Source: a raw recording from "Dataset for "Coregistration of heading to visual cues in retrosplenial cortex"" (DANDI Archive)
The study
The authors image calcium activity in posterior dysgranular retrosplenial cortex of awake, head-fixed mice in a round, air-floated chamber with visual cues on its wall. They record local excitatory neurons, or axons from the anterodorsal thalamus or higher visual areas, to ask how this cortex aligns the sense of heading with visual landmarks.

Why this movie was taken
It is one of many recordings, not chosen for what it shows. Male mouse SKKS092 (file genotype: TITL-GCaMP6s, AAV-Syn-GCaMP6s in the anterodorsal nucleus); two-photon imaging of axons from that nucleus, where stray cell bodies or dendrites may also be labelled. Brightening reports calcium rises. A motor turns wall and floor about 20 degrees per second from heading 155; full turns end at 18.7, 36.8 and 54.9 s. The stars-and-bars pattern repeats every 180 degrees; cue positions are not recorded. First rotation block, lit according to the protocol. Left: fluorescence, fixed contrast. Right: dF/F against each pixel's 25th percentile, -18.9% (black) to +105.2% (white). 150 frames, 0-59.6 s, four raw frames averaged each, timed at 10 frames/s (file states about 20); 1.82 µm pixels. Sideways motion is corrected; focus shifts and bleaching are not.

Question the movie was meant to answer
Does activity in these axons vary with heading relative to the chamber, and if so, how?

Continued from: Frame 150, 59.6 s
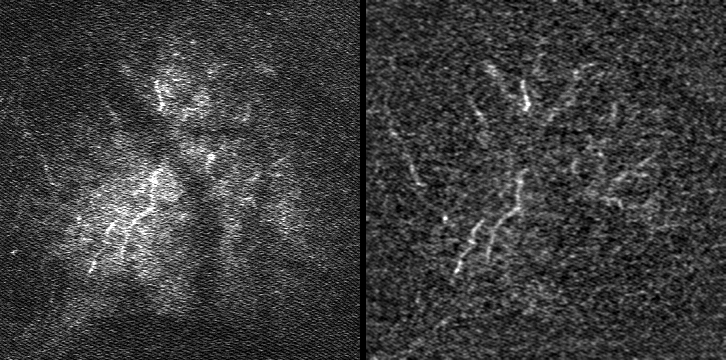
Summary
Anterodorsal thalamic axons carry heading signals into retrosplenial cortex. Spikes admit calcium into axons and boutons, and GCaMP6s reports it with a delay. Activity here was sparse and changed hands among processes. A left-centre arbor loaded at 3.6-4.8 s and emptied by 8.0 s. A hook and near-vertical process were active from 9.6 to about 13 s, dipping at 11.6 s, and a branched upper-centre process followed at 15.2-16.8 s. A different left-centre arbor was active at 21.2-22.8 s. Far-left puncta stayed raised from 23 to about 33 s and rose again at 43-46 s. A horizontal upper-centre process was bright at 30-31, 34-36 and 46-47.6 s, and a right-hand branching process at 36-40.8 s. Crowded episodes came at 30.8, 45.6-46.4, 55.6-56.8 and 59.6 s, with near silence between, as at 55.2 s. Gradual decays, often halving in 1-2 s, suit calcium clearance. Abrupt swaps of outline, with haze and upper-right patch changing oppositely, suggest the plane also moved through depth. In other work, boutons change brightness when the plane shifts by only a few micrometres [PMC7318612], so brightening is not always firing.

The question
Not established. Activity varies during rotation, but no process repeated reliably once or twice per turn. The two left-centre arbors (3.6-4.8 and 21.2-22.8 s) are about a turn apart yet are different neurites. The far-left puncta came back after about 20 s but had stayed raised over half a turn. The left-centre fork appeared from 17.6, at 35.2, from 38.0 and from 49.6 s, the bent upper-centre process at 27.6-28.8, 33.6 and 40.0-40.8 s, and the horizontal one at 30, 34 and 46 s; apart from the fork's brief return at 35.2 s, these do not follow turns or half turns. Across the whole block, the pattern of lit processes was no more alike at matching headings than at others, although two clean one-turn repeats would have shown. It was more alike when quiet tissue in the opposite half of the field also looked alike, as expected if depth decides much of what is seen. That cuts both ways: a tuned axon, such as the 3.6 s arbor, may have been out of plane at its next turn. In rats turned passively, landmarks keep anterodorsal preferred directions stable [PMC9770022], so tuning remains plausible. Three turns, shifting depth and unknown cue positions prevent a preferred heading or tuning width from being assigned, and pattern-following is unsupported but not excluded.

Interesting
1. Smooth processes point toward the centre when bright together at 21.6-22.0, 45.6-46.4, 55.6-56.8 and 59.6 s. They could be dendrites of stray labelled neurons, or axons sharing a burst; in granular retrosplenial cortex, anterior thalamic axons and apical dendrites share the top of layer 1 [PMC8233040]. I have low confidence in either. A depth stack, or sparse labelling with a presynaptic marker, would show whether they join a cell body.

2. A far-left fibre is raised, with a dip near 55 s, from 52.4 to 59.6 s, over more than 120 degrees of rotation. It may carry broadly tuned or state-related input, or may simply have come into focus. Confidence is low. Imaging several planes with a calcium-insensitive marker, in light and darkness, would separate these.

3. Whole sets return together off the turn rhythm: beaded far-left processes with a central punctum near 1, 32.4, 36 and 41 s, and the horizontal process with a right-hand fibre near 35 and 46.8 s. The brain probably moves between preferred depths as the mouse braces or walks, though arousal could drive these sets as groups. I am moderately confident that depth contributes, but not about its cause. Filming posture and eyes, with a depth marker and a blank wall as control, would test this.

